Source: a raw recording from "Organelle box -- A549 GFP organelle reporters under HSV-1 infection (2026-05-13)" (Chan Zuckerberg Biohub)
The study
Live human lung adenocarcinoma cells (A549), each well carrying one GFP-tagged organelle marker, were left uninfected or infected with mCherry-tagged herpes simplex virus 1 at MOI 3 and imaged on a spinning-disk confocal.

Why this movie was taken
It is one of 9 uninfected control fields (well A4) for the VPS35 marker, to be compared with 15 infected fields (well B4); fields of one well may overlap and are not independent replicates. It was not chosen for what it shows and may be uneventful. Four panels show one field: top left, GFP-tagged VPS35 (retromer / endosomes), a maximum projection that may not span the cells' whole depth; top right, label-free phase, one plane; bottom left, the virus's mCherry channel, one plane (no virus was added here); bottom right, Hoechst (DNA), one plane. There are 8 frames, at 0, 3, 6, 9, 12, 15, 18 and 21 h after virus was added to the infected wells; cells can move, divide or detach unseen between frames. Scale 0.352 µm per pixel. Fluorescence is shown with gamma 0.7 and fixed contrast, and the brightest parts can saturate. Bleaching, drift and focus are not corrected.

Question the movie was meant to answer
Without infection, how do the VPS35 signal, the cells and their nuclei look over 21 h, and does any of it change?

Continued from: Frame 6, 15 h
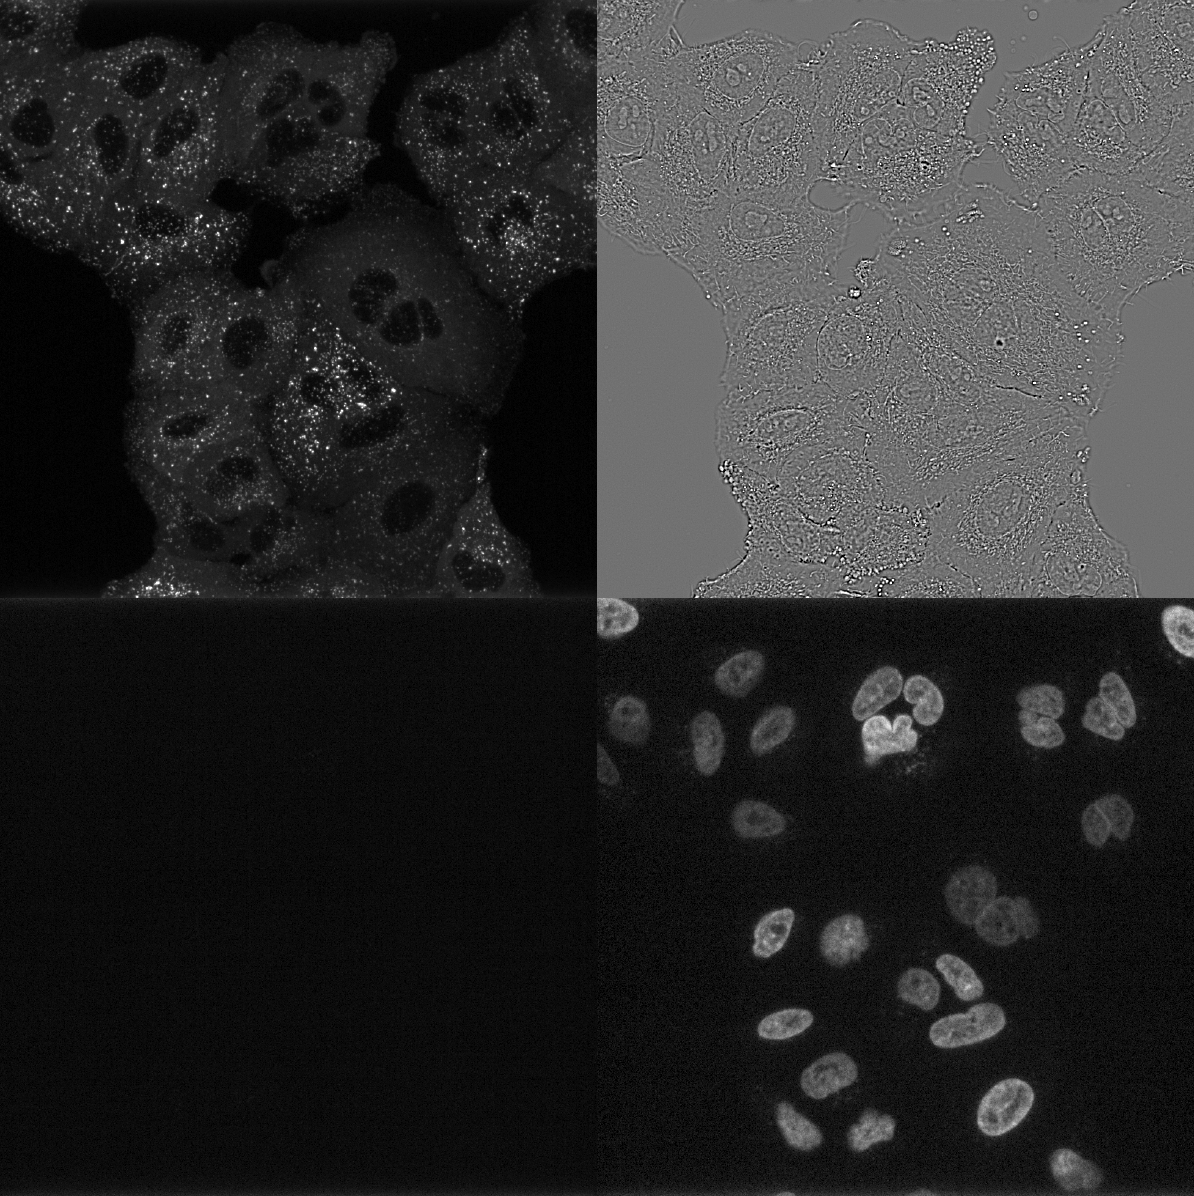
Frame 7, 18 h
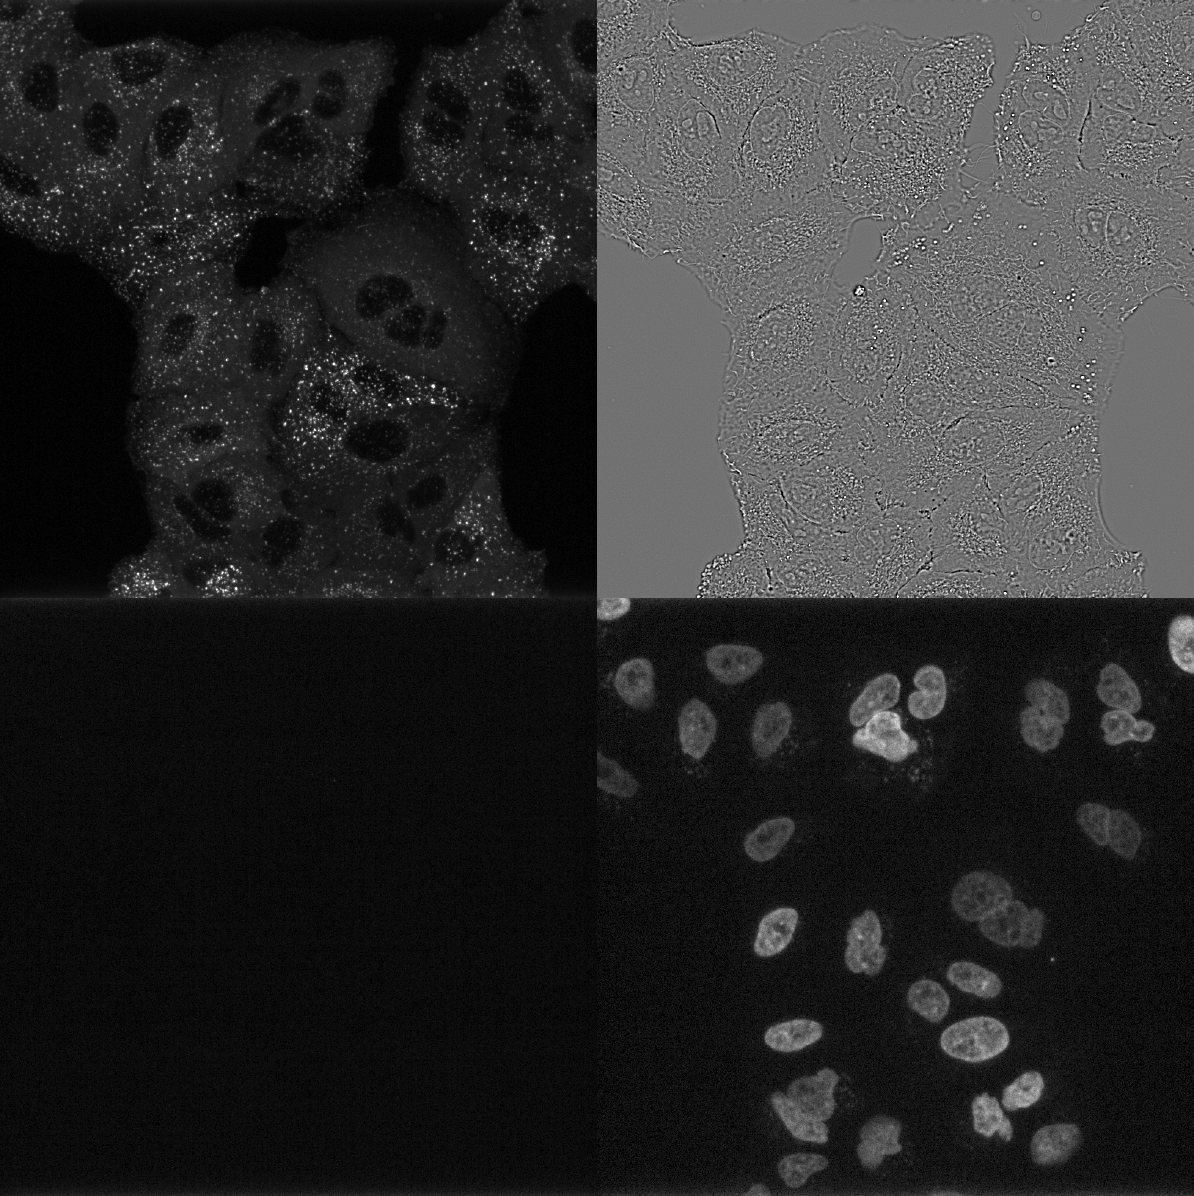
The cells keep proliferating and repairing their contacts. In the lower island, a large oval nucleus is replaced by two small nuclei about 15 µm apart, one still irregular, which best fits another division between frames. Both daughters are already flat, with sparse VPS35 puncta like the parent's. The grainy nucleus suspected of prophase is now elongated and constricted within a narrower cell, so that reading is weakened; reshaping is likelier, though closely abutting daughters are possible.

The bleb-like bodies at the upper sheet's edge have largely disappeared and its margin has smoothed, supporting transient contraction. Only fine fibres now cross to the right-hand group, while the gap beside the multinucleate cell has become a small enclosed hole. In the right-hand group, one nucleus has budded a small lobe, and the abutting pair persists.

Faint Hoechst specks now lie beside several nuclei, favouring dye in vesicles over DNA fragments from one damaged cell. VPS35 remains punctate, and mCherry dark.

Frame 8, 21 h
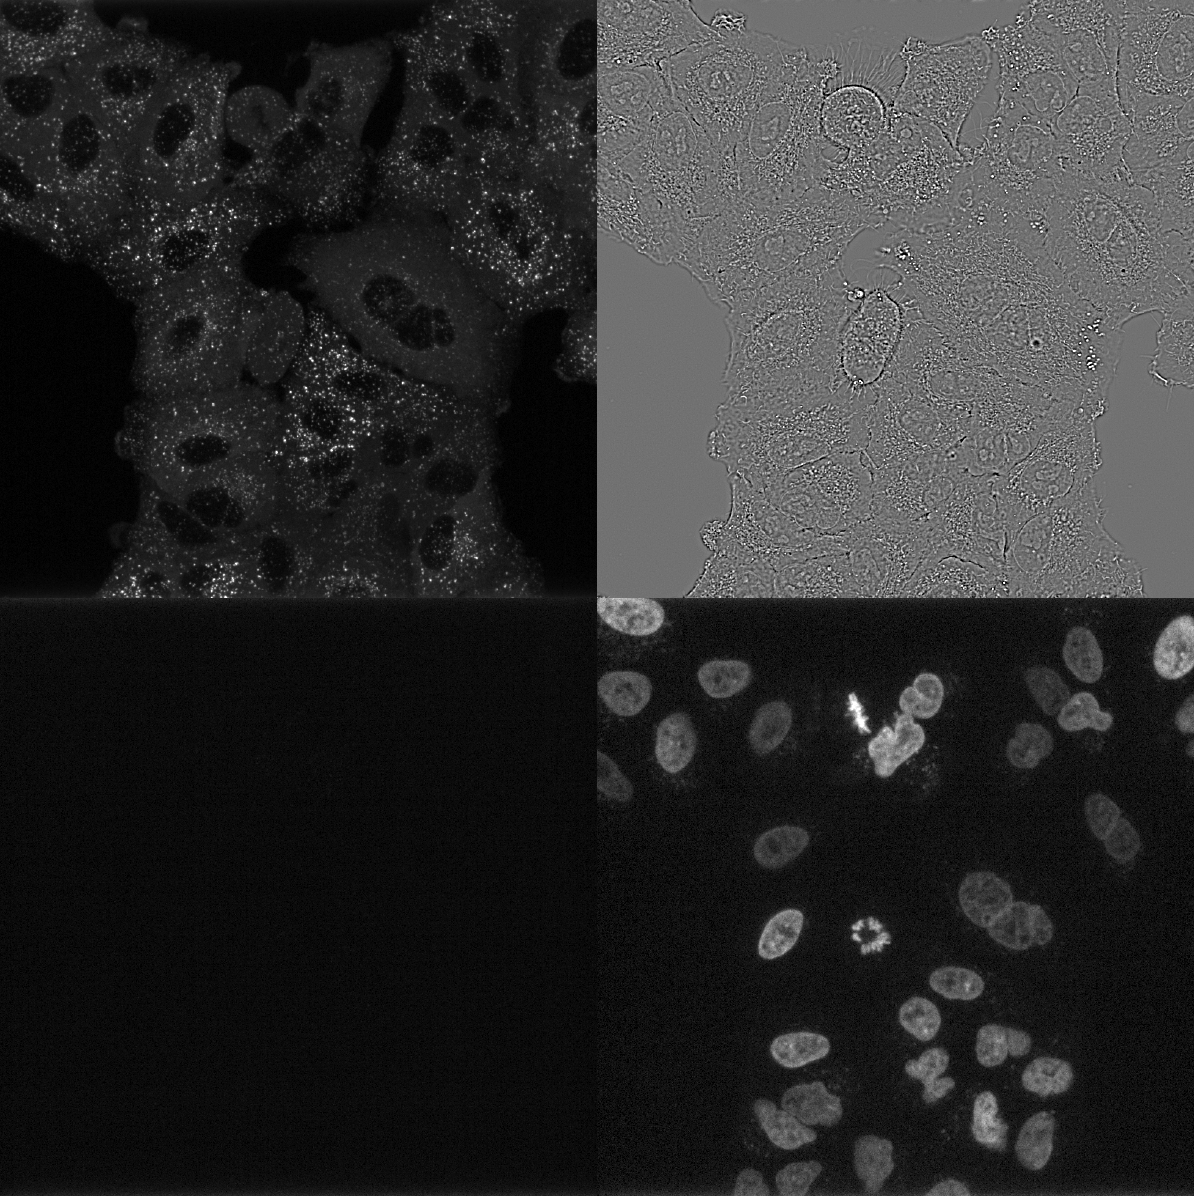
Two cells are in mitosis, having rounded up as their chromosomes condensed. In the upper sheet, an oval nucleus beside the bright folded one has become an edge-on metaphase plate, and the cell's withdrawal leaves retraction fibres on the substrate. In the lower island, the constricted nucleus has become a chromosome ring, fitting prometaphase or metaphase viewed along the spindle axis; this argues against abutting newborn daughters at 18 h. VPS35 haze fills the former nuclear areas around the chromosomes in both, as expected after envelope breakdown. Both keep puncta, about as many per projected area as other cells, but nearly all are faint. The upper cell had few bright ones before, while the lower cell had more. Some puncta lie inside the chromosome ring, and in other human cells early endosomes do populate the metaphase spindle (PMC6163544).

A large oval nucleus in the lower island is replaced by two smaller, lobed ones, probably another division. In the right-hand group, the abutting pair now lies about 21 µm apart, favouring two daughter nuclei over one folded nucleus, as that group moves closer to the upper sheet.

VPS35 remains punctate in interphase cells, and mCherry stays dark. Across 21 h, uninfected cells therefore keep dividing and migrating, so rounding, lobed nuclei and shifting puncta are not by themselves signs of HSV-1.

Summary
Retromer, with VPS35 as its core subunit, sorts cargo on endosomes, and here VPS35 stays in puncta over a cytoplasmic pool throughout, though nearly all puncta are faint in the two mitotic cells at 21 h. Around this fairly steady system, A549 cells migrate, divide and merge their islands. At 0 h the lower island is isolated, while an elongated cell links the upper sheet to the right-hand group until it leaves by 3 h. The upper and lower islands join by 6 h, with a thin bridge to the right-hand group, and most of the field is linked by 12–15 h, though gaps open and close as cells contract and respread. One division is caught at 6 h as paired dense chromatin masses, which become interphase nuclei by 9 h. Others are inferred from paired nuclei at 6, 15, 18 and 21 h. A cell at the lower border probably enters mitosis at 12 h, and two rounded cells are clearly mitotic at 21 h. Nuclei rise from roughly 25 to the high thirties, partly because cells enter the field. No cell shows clear apoptosis, and the folded bright nucleus and large trinucleate cell persist.

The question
Largely answered for this field. Uninfected cells keep punctate VPS35 and largely exclude it from interphase nuclei at every time, with no field-wide switch in pattern. Cell cover grows from about 45% to 63% of the field while total projected VPS35 signal stays within about 10% (5% higher at 21 h), so signal per covered area falls by about a quarter. Puncta density falls from about 90 to 77 per 1000 µm², mostly by 12 h, and puncta hold a steady tenth or so of the signal. A second field of this well shows the same trends. Spreading and thinning, dilution by growth and bleaching could each contribute, and the movie cannot separate them. Nuclear Hoechst also dims gradually, and many nuclei are blurred at 0 and 3 h, so early shapes are less certain.

Individual cells do change: puncta cluster and disperse (3, 9 and 12 h), and haze fills the former nuclear areas in mitosis (21 h). Cells become more crowded and connected (compare 0, 12 and 21 h). Most interphase nuclei stay oval, but lobed, paired and condensed ones also appear (6, 9, 12 and 21 h). mCherry stays at background. Three-hour gaps hide most divisions, and one field cannot represent all controls.

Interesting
1. One right-hand cell starts with a single nucleus, has a multilobed cluster at 9 h and two abutting nuclei or lobes from 12 to 21 h, with no clear border between them. Failed cytokinesis or faulty mitosis could explain this and perhaps the trinucleate cell's origin, but the total nuclear area rises only from about 225 to 255–285 µm², so deep folding of one nucleus also fits. Confidence is low to moderate; five-minute imaging with membrane and histone markers would test it.

2. The brightest VPS35 cell appears to pass its large puncta to both daughters, and the area stays bright at 21 h. Heritable reporter expression or endosomal load could explain this. Confidence is moderate; lineage tracking with reporter measurement and endogenous VPS35 staining would separate them.

3. Both mitotic cells at 21 h keep a usual projected density of puncta (about 70–75 per 1000 µm²), but bright ones are scarce (0–3 against about 21 across the field). Bright puncta remain in the dividing cell at 6 h and the probable mitotic cell at 12 h. Some retromer may leave endosomes, or endosomes may break up, at some mitotic stages; rounding may instead move bright puncta out of the imaged depth. The upper cell had few bright ones beforehand. Confidence is low; full-depth stacks with an endosome marker would decide.

